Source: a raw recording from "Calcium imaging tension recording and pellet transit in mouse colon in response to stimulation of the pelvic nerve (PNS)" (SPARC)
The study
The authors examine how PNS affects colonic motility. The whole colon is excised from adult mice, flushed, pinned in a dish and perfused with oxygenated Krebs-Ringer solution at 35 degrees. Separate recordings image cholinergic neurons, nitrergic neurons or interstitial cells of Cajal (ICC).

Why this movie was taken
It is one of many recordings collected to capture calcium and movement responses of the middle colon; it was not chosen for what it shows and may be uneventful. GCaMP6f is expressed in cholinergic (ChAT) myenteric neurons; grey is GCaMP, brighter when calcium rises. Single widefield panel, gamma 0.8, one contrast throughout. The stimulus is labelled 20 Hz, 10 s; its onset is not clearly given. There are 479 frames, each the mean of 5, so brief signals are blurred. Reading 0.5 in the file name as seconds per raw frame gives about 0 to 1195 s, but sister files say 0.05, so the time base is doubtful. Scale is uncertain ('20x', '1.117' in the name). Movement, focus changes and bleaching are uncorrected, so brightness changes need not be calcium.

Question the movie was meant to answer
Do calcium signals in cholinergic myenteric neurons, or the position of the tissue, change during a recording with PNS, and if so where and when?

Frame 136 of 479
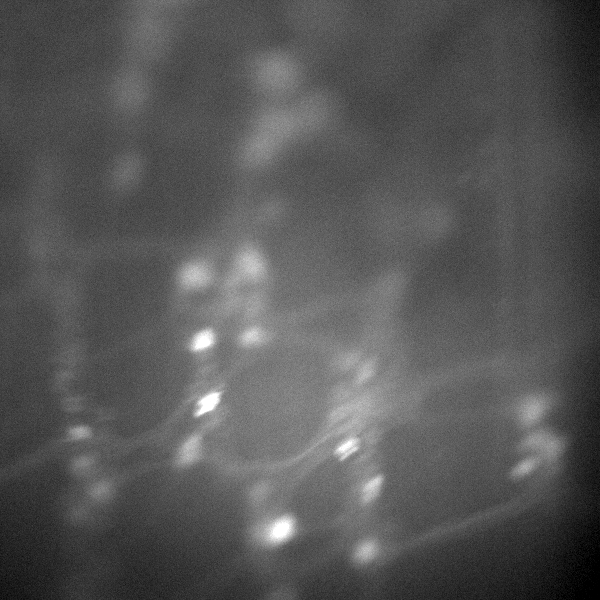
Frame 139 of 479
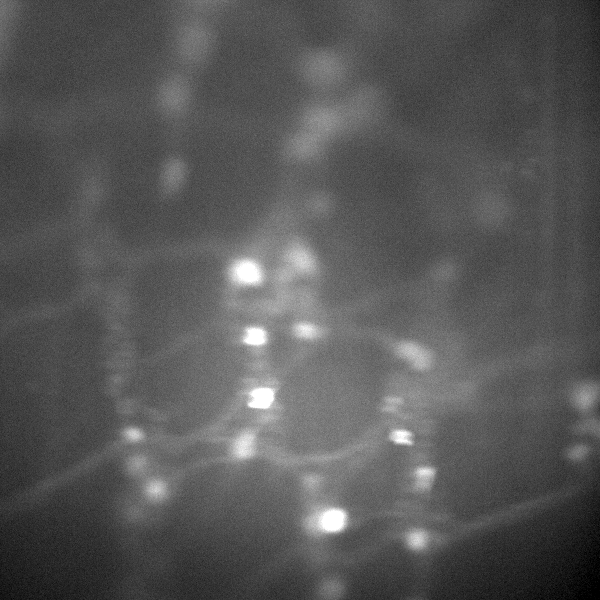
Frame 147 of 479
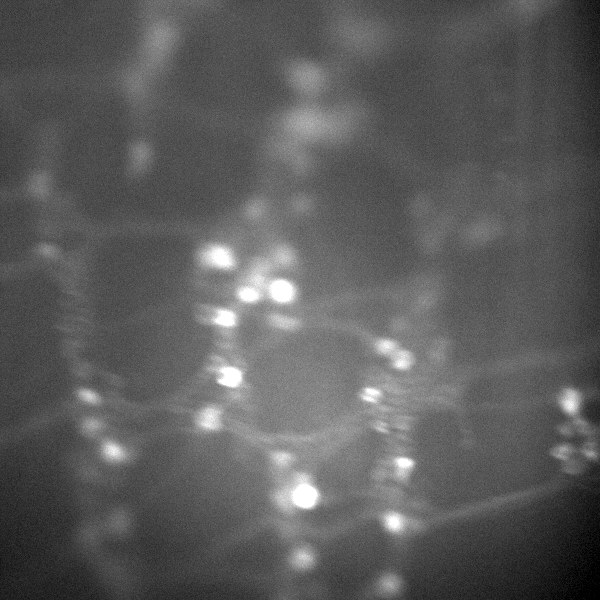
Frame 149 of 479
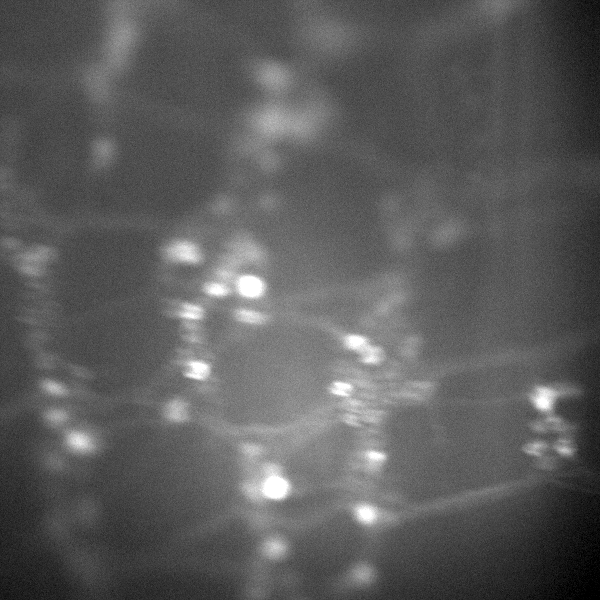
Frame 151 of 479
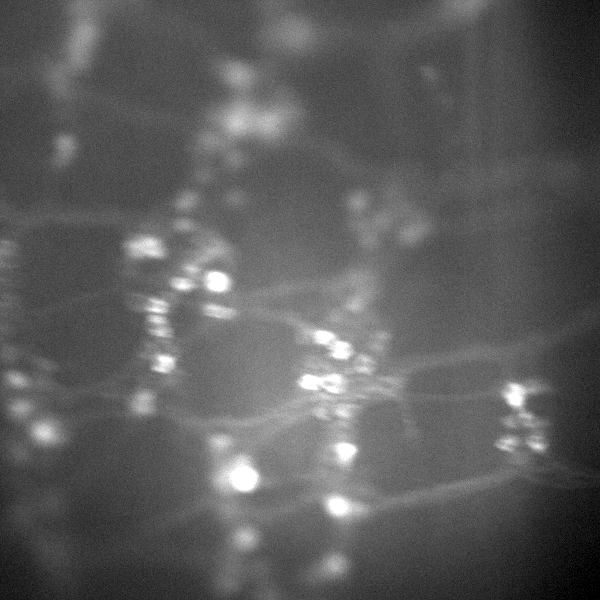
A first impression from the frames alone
The burst lasts about as long as a 10 s train, which could give the missing stimulus window. The notes put the abrupt onset at frame 124. Cells are still widely bright at 164 and clearly lower by 175. At 0.25 s per averaged frame, 40 frames from onset ends at 164, so the widespread decline starts close to 10 s after onset. Neurons driven by a train can join late because of threshold or polysynaptic delay, but they should all lose the drive together. A common end despite staggered starts would be a stimulus signature that onset alone cannot give. Some cells fade by 155-161, and a spontaneous contraction could last a similar time, so this is a lead and not proof.

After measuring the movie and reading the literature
Gut nerve burst roughly matches ten-second stimulus
A burst of calcium activity in gut neurons starts about one second after the time a matching published protocol gives for a ten-second nerve stimulation, and many cells dim a few seconds after its nominal end, but their stops are as spread out as their starts and a later unstimulated burst ends just as abruptly, so the dimming cannot be used to tell when the stimulus ended.

The reader saw a burst of calcium activity in cholinergic myenteric neurons begin at frame 124 and fade around 164-175. They proposed that this 10 s span marks the missing 10 s pelvic nerve train, because driven cells should stop together even if they start apart.

The test this needs, ends tighter than starts, fails. In 31 tracked somata the last frame above half maximum is as scattered as the first (MAD 9 against 8 frames), and steepest falls are no tighter than steepest rises. Steepest falls lie in 162-171 in only 12 of 31 cells; 8 fall by 160 and 11 at 174 or later. This meets the reader's own refuting condition. Falls do cluster at 166-168, beyond shifted traces (0 of 500), but that null leaves shared motion and focus in place. With one selection rule, 18 of 27 cells fall together in this burst, and 14 of 17 do so after a burst at frame 219, long after any nominal train, with somata still in focus. A synchronous end is therefore not a mark of stimulation in this movie.

The window itself is close to the published one. The record gives no onset, but PMC11937701, a matching study, states 20 frames per second, 2-minute videos and 10 s of PNS at 30 s. That puts the train at averaged frames 121-160, an inference without a log for this file. Whole-frame brightness makes its largest step at 124-125, with the right ganglion first, about nine frames before large movement. The paper reports PNS responses within 1 s in early cells and others joining during movement. Here 8 of 31 cells reached half maximum before movement and 23 during it. A step at 217 is nearly as large, so step size alone does not prove a stimulus.

None of 5 other PNS movies shows the fall as a standout event, and three brighten most near 190-200. They carry other reporters and whole-frame signals are crude, so this is weak evidence; there is no sham.

The best reading is an evoked contraction programme whose start follows the train and whose end has several possible causes, none tested: lost drive, different response durations (86%, 64% and 15% of a spontaneous contraction), calcium decay and focus. Averaging over 0.25 s cannot make second-scale spreads, but clipping in frames 138-164 and defocus distort the decline.

The stimulus time is already in print, and the proposed new marker does not work here. Whether a subset stops with the train needs raw frames, trigger times and trains of different length.

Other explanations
1. Cells lose nerve drive together at train end (about 10%). For: 12 of 31 steepest falls lie at 165-171, 1-3 s after nominal train end. Against: 19 of 31 do not; ends are as spread as starts; rebounds; a later burst ends as synchronously (14/17 against 18/27 cells, same rule).
2. End set mainly by the contraction programme (about 50%, a version of the best explanation). For: early and middle cells are active for 86% and 64% of a spontaneous contraction and PNS recruits the same substrate; three other PNS movies brighten most near 190-200. Against: the main fall does come soon after 160. Untested here.
3. Spontaneous contraction that happens to coincide (about 10%). For: no log, and a nearly equal step at 217. Against: the largest step falls within 1 s of the published stimulus time.
4. Focus, movement or clipping. Cannot make the onset at 124, which precedes large movement; may shape the decline and delays it in clipped cells. The mean of 5 frames spans 0.25 s, too short to create or hide spreads of 2 s or more, but it hides sub-second order. The 8-bit single-contrast export causes the clipping.

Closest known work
PMC11937701 (opened, passages read): nearest. Same: mouse lines, preparation, stimulus, early onset within 1 s, staggered later onsets; it states the stimulus time outright. Different: no offset locked to train end for PNS in the passages read; for proximal EFS it says responses persist for variable times during the movement, which speaks against a common stop. Left as new: only a per-cell offset measurement in one movie, which is negative.
PMC8365335 (opened, passages): ChAT-GCaMP6f colon neurons, single-event half-decay about 0.55 s; connective stimulation, no pelvic nerve.
PMC4639702 (opened, passages): GCaMP3 neurons tracked in moving mouse colon, mixed responses during CMMC; no PNS in the passages read.

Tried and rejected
First registration call failed on a library argument and was rewritten. Phasic-movement period as a check of the time base gave inconsistent values (about 18-59 frames, often at the edge of the search range) and was not used, so the time base rests on text alone. My first claim that the burst at 219 ends more tightly was biased by cell selection; with a matched rule it is equal or slightly tighter. Ganglion box means as a focus-insensitive measure were too affected by background and edge loss. Whole-frame falls in other movies mix sources.

